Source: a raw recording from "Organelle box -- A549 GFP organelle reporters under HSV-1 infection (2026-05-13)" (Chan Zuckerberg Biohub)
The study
Live A549 human lung adenocarcinoma cells, each well carrying one of eight GFP-tagged organelle markers, were left uninfected or infected with mCherry-tagged herpes simplex virus 1 (HSV-1) at MOI 3 and imaged on a spinning-disk confocal every 3 h.

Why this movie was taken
It is one of 15 fields of the infected well C3, collected so that an organelle marker, cell shape, virus signal and nuclei can be followed together; nine fields of uninfected well D3 serve as the control for this marker. Nobody chose this field for what it shows. Four panels of one field: top left, GFP-tagged COG8 (Golgi marker), maximum projection that may not span the whole cell depth; top right, label-free phase, one plane; bottom left, viral mCherry, which fills infected cells, one plane; bottom right, Hoechst (DNA), one plane. Eight frames, at 0, 3, 6, 9, 12, 15, 18 and 21 h after virus addition; 0.352 µm per pixel. Contrast is fixed, fluorescence has gamma 0.7 and the brightest parts can saturate. Bleaching, drift and focus are uncorrected; cells may move, divide or detach unseen between frames. Fields of one well may overlap and are not independent replicates.

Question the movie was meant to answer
Do the COG8 signal, cell shape, viral mCherry and nuclear DNA stain change over 21 h after HSV-1 is added, and if so when and in which cells?

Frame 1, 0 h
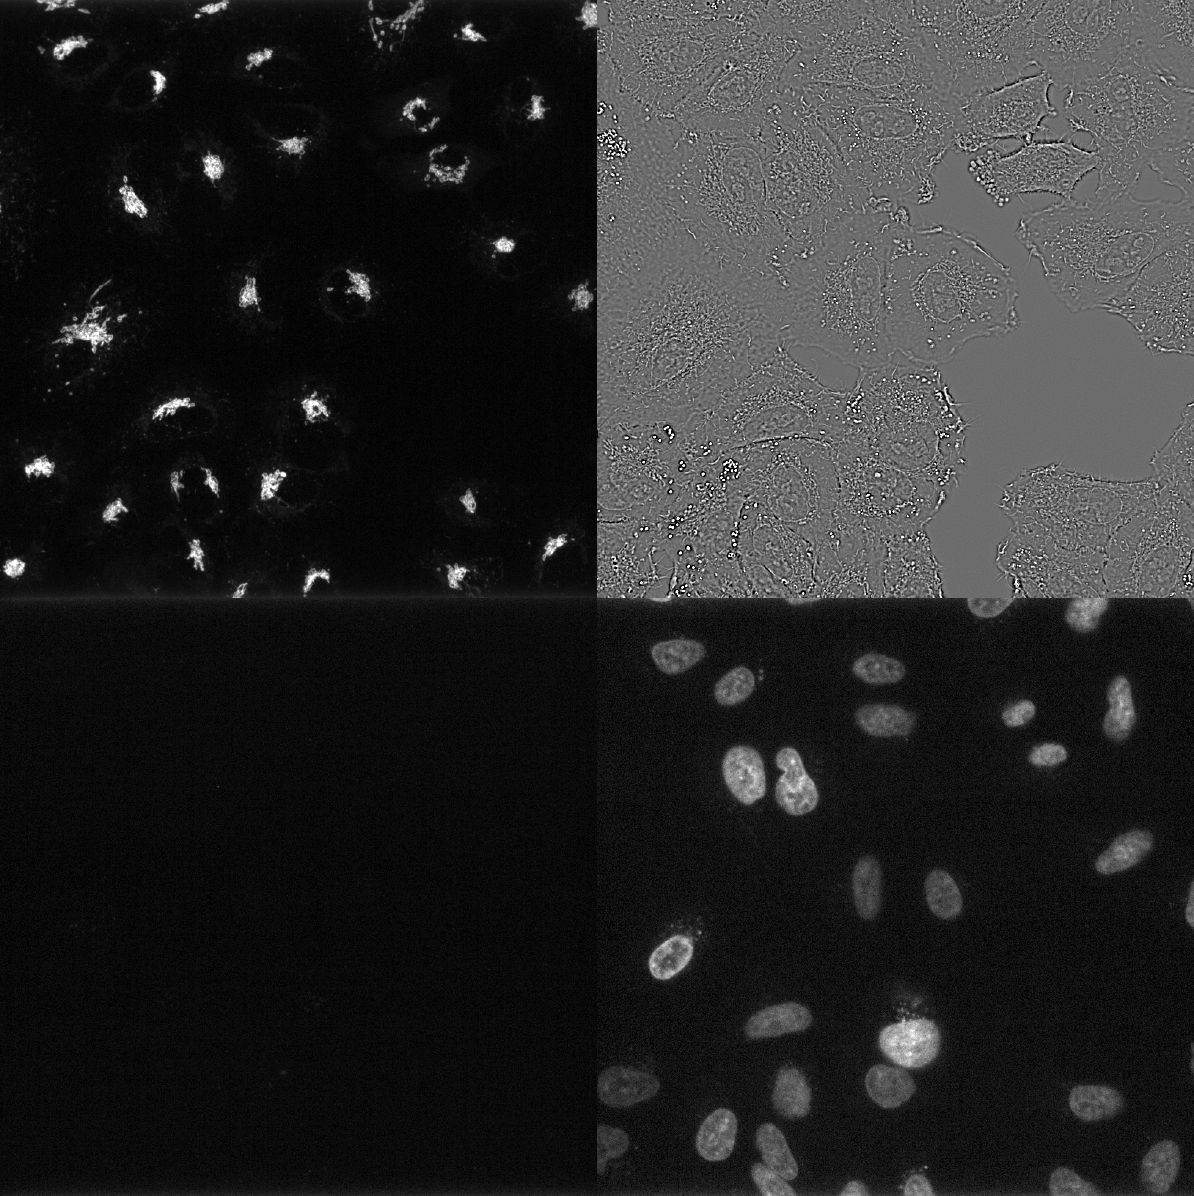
These A549 lung carcinoma cells keep their Golgi as a compact ribbon beside the nucleus, normally gathered there by dynein-driven transport along microtubules. COG8 belongs to the COG complex, which tethers vesicles recycling enzymes between Golgi cisternae, so COG8-GFP reports where those membranes lie. HSV-1 will test this arrangement: its genome replicates in the nucleus, its glycoproteins mature through the Golgi, and its capsids acquire their final envelope from trans-Golgi or endosomal membranes. In other cell types, infection fragments and disperses the Golgi.

At 0 h the cells look uninfected. Viral mCherry is essentially at background, as expected before viral genes have been expressed, though this cannot show which cells have taken up virus. Most cells are flat and spread in a sheet bordering an open gap, with oval interphase nuclei of textured chromatin and a tight juxtanuclear COG8 cluster.

The population already varies. Two contracted cells by the upper end of the gap have small nuclei ringed by COG8, while a very large, flat cell on the left has a looser Golgi with tubules and scattered elements. One nucleus is deeply lobed, and Hoechst intensity differs between cells, perhaps through DNA content or dye uptake. These differences precede any detectable viral expression, so similar shapes later cannot automatically be blamed on HSV-1.

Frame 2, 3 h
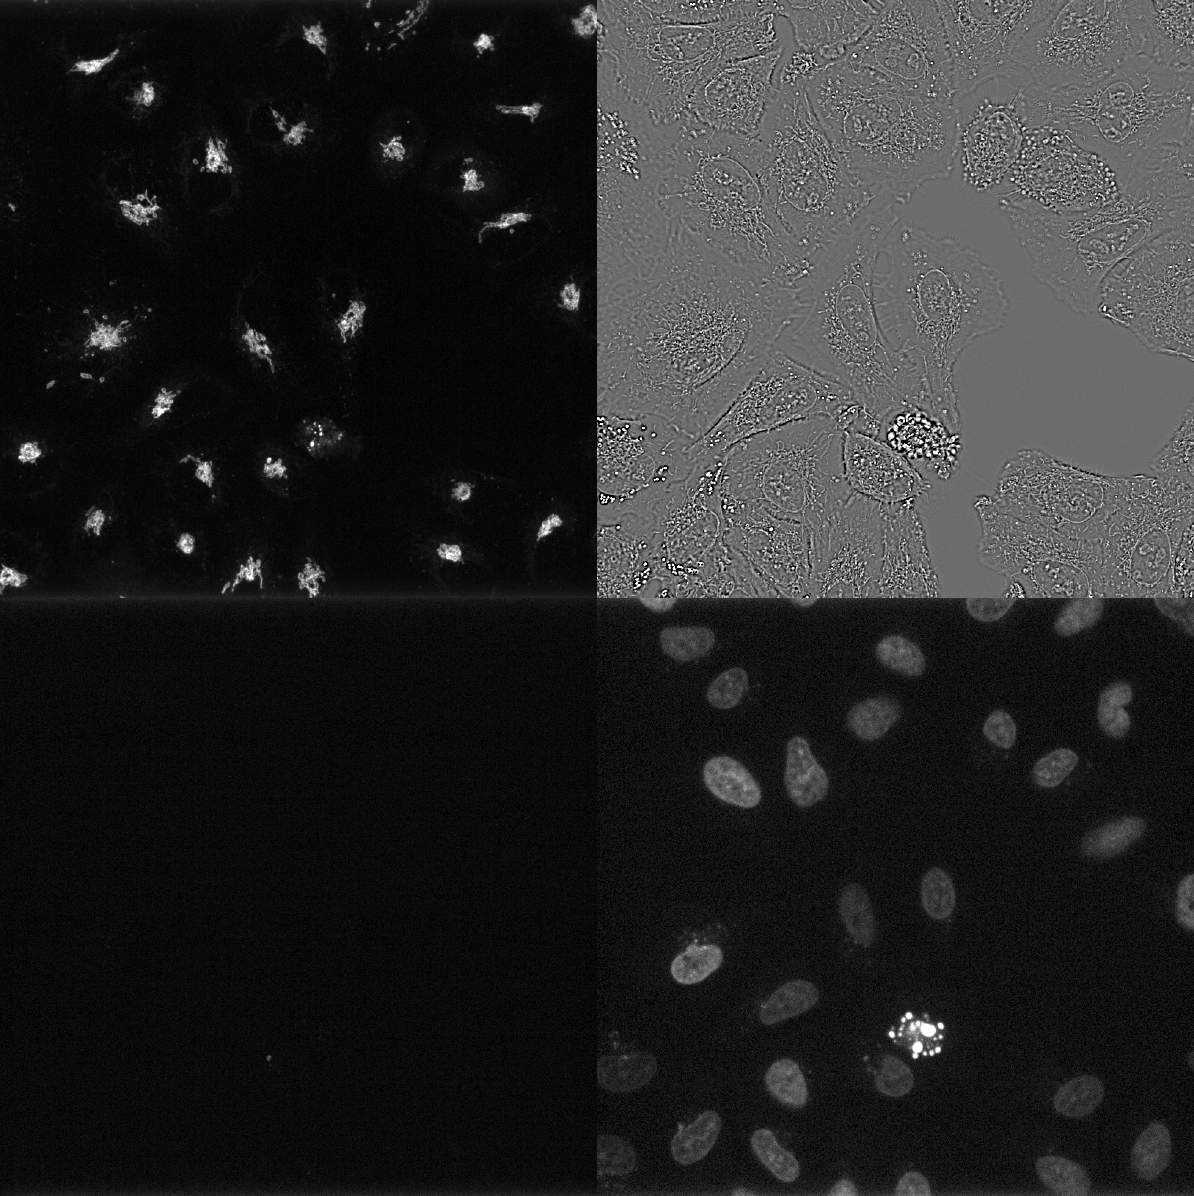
One cell at the edge of the gap has died, apparently by apoptosis. Its large, Hoechst-bright nucleus is now a cluster of intensely stained, condensed balls. The cell has shrunk into a blebbed mass, and its COG8 ribbon has become a few bright puncta in a diffuse haze, as expected when caspases cleave Golgi tethers and nuclear proteins. It has no detectable mCherry, so HSV-1 cannot be assigned as the cause; spontaneous death or dye and light stress is also possible.

The other cells still show no clear mCherry, and most keep a compact juxtanuclear COG8 cluster. Viral entry or early gene expression may be under way without yet yielding enough mature reporter.

The two contracted cells have filled out: their nuclei have enlarged and the COG8 around them has gathered into single clusters. They were probably recently divided sisters reassembling the Golgi in early G1, though the division itself was not seen. Hoechst is dimmer in many surviving nuclei, which may reflect dye or bleaching rather than chromatin change.

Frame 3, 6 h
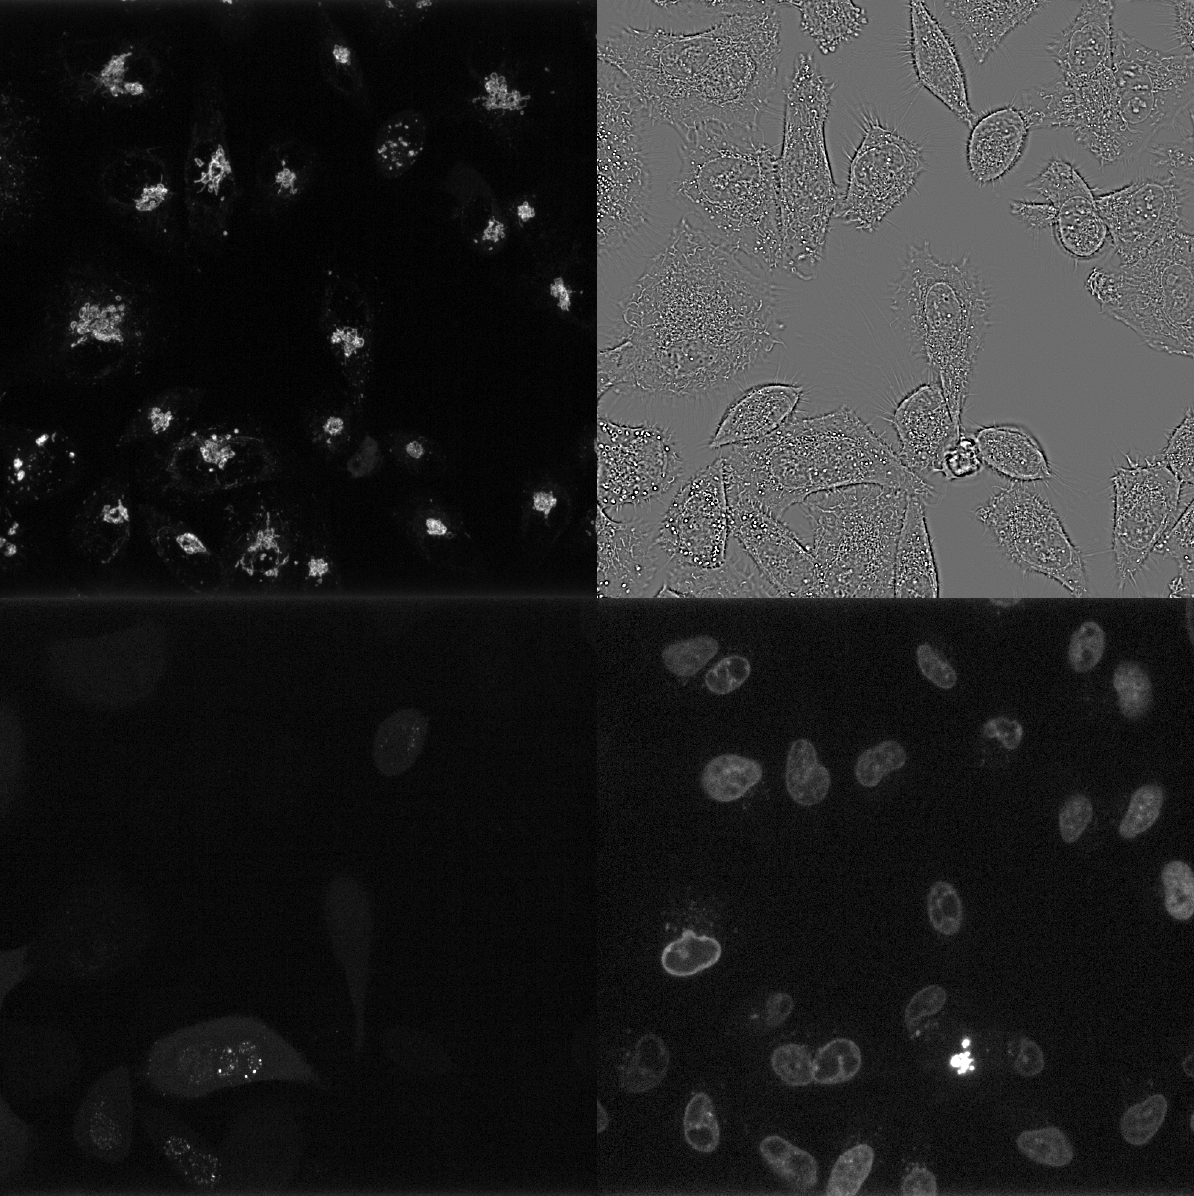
HSV-1 is now visibly expressing genes, and its host cells are fusing as well as retracting. mCherry has risen above background in about a third of cells, most strongly in a large lower cell with two abutting nuclei. Bright puncta over its nuclei and those of two neighbours perhaps mark viral protein gathering at assembly sites.

Three pairs of neighbours appear to have joined since 3 h. The upper-left pair share one even mCherry fill and a merged COG8 cluster. The upper-right pair share a single COG8 cluster between their nuclei, and the large lower cell holds two nuclei where a mononucleate cell lay. Viral glycoproteins can fuse neighbouring cells (PMC8472851), and nuclei already separate at 3 h argue against division.

Many nuclei have Hoechst-poor voids with DNA at the rim, as when replication compartments displace chromatin (PMC6832731). The huge left-hand cell shows this with barely visible mCherry, so reporter brightness is a poor guide to stage.

The sheet has broken up: bare area has nearly doubled, to about a fifth of the field, and cells trail retraction fibres. Uninfected fields close their gaps over the same hours, so general imaging stress is an unlikely explanation even in mCherry-poor cells.

COG8 is scattered in one rounded, mCherry-positive upper cell, swollen or ring-like in others, and clustered in most. The apoptotic cell has condensed further.

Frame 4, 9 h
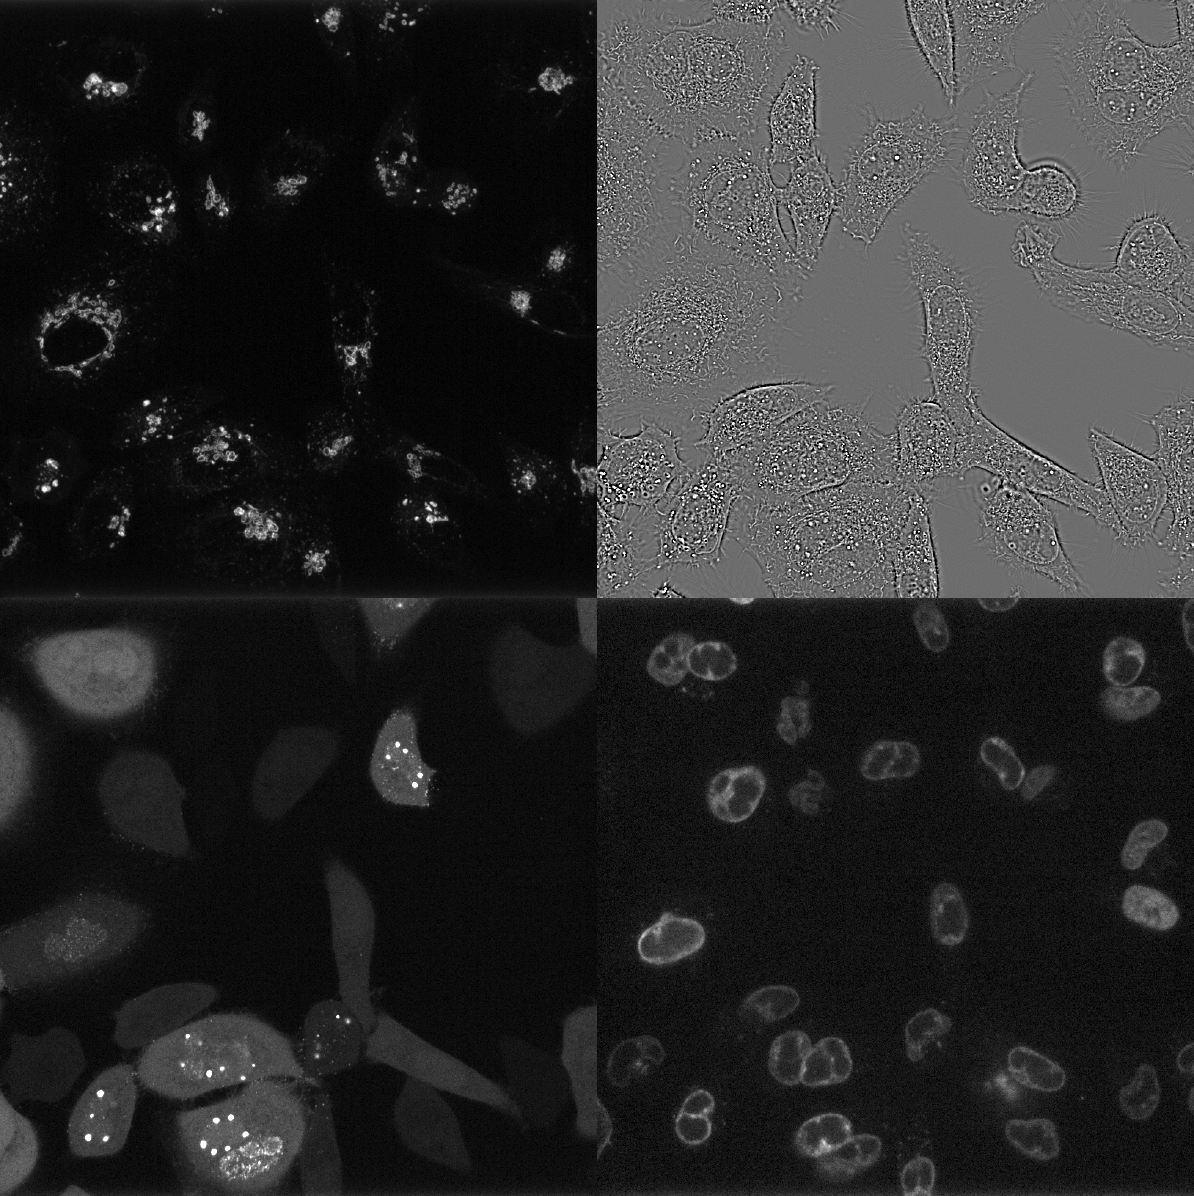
HSV-1 late gene expression is probably now well under way across much of the field: mCherry has risen in most cells, while hollow nuclei with Hoechst-rich rims show viral compartments continuing to displace host chromatin. In several cells the fine nuclear puncta have given way to a few larger foci, suggesting that viral protein is coalescing, though some similarly hollow nuclei have only diffuse signal.

Cell fusion has probably continued. Two lower neighbours, one with nuclear puncta at 6 h and one without, now lie within one mCherry-filled outline with touching nuclei and a shared COG8 cluster. The upper-left and upper-right pairs also have adjoining nuclei in a single filled outline.

The Golgi is losing its ribbon unevenly. In the huge left-hand cell, COG8 has spread from one cluster into fragments encircling the nucleus, consistent with altered microtubule organisation or membrane traffic. Right-hand cells with little mCherry keep textured chromatin and compact COG8, linking the change to infection stage.

One mCherry-poor elongated cell has probably divided, leaving two small, lobed nuclei, each with its own Golgi. The rounded upper cell has respread and others have elongated, so the 6 h contraction was partly reversible. The apoptotic chromatin has largely dispersed or detached.

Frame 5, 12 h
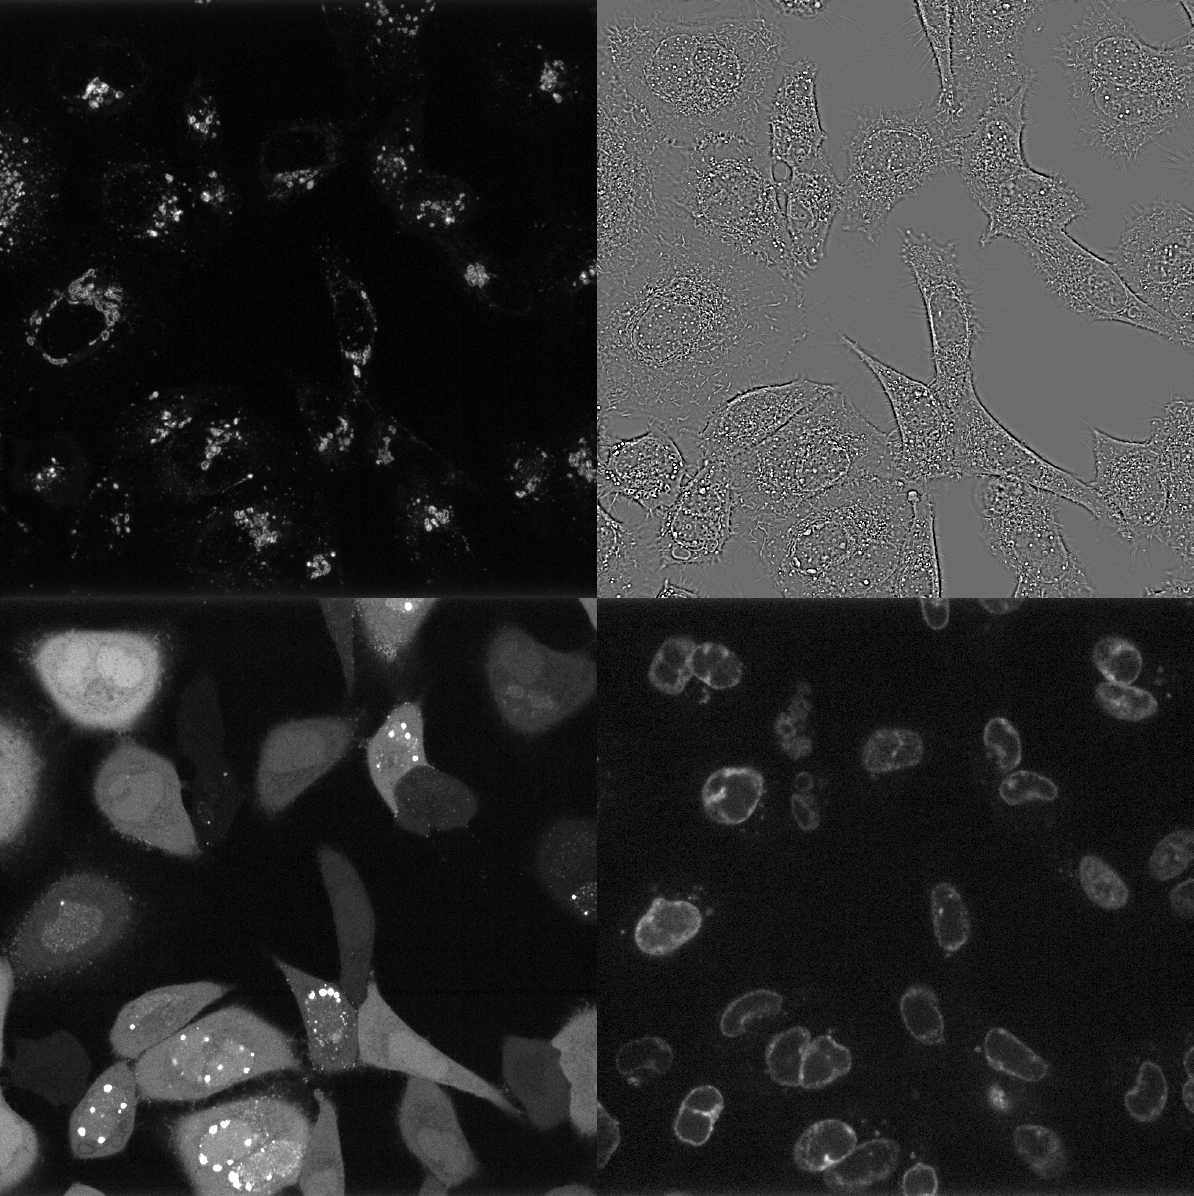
HSV-1 expression has spread into cells that lagged at 9 h. mCherry has strengthened in most positive cells and is now enriched over several nuclei. In the newly tapered cell beside the central elongated one, a few nuclear spots have multiplied and enlarged along the nuclear rim, probably as viral protein accumulates at assembly sites. One mCherry-poor right-hand cell now has faint fill and puncta, while its elongated neighbour remains dark with textured chromatin and compact COG8.

The formerly round cell against the upper focus-bearing cell has respread and gained mCherry; its nucleus is now hollow and its COG8 looser. COG8 has also stretched around the nuclei of the central elongated and upper middle cells, which lack bright foci, so Golgi redistribution does not require them.

The probable daughters have faint mCherry and nuclei split into small chambers, suggesting faulty nuclear reassembly after mitosis; viral or dye-related damage is possible. The huge cell's nuclear interior looks less hollow, perhaps through a focal shift.

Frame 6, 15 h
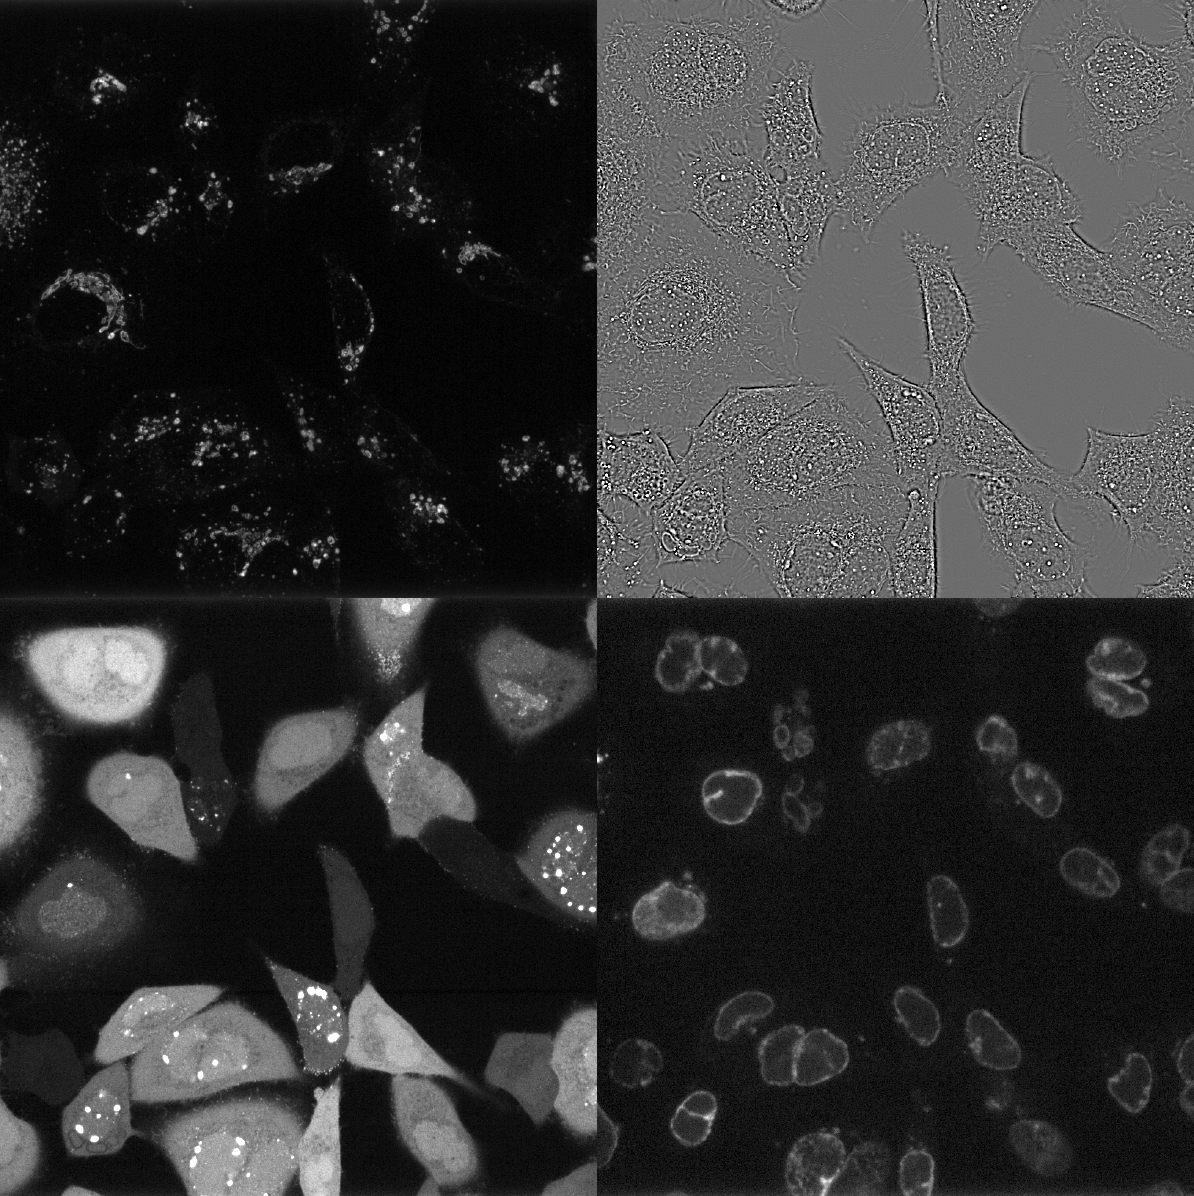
Late cells are catching up with early ones in viral expression. The dimmer of two adjoining upper cells has raised its mCherry about fivefold since 12 h and now matches its focus-bearing neighbour. Its own gene expression can explain this; matching brightness does not show that the cells have fused, and their two nuclei remain separate. Puncta extend through the focus-bearing cell toward the junction, perhaps as viral protein or particles gathering at a cell contact.

The right-edge cell has gone from faint fill and a few spots to many large foci over its nucleus. Its elongated neighbour now has a hollow, Hoechst-rimmed nucleus while mCherry is barely visible and COG8 only slightly spread, so chromatin displacement there precedes strong reporter signal and wide Golgi dispersal.

COG8 has scattered further in several lower cells, but the huge cell's perinuclear ring has drawn into a one-sided crescent, so its Golgi is still being rearranged. Puncta have multiplied over one fragmented daughter nucleus, supporting infection there without showing what caused the fragmentation.

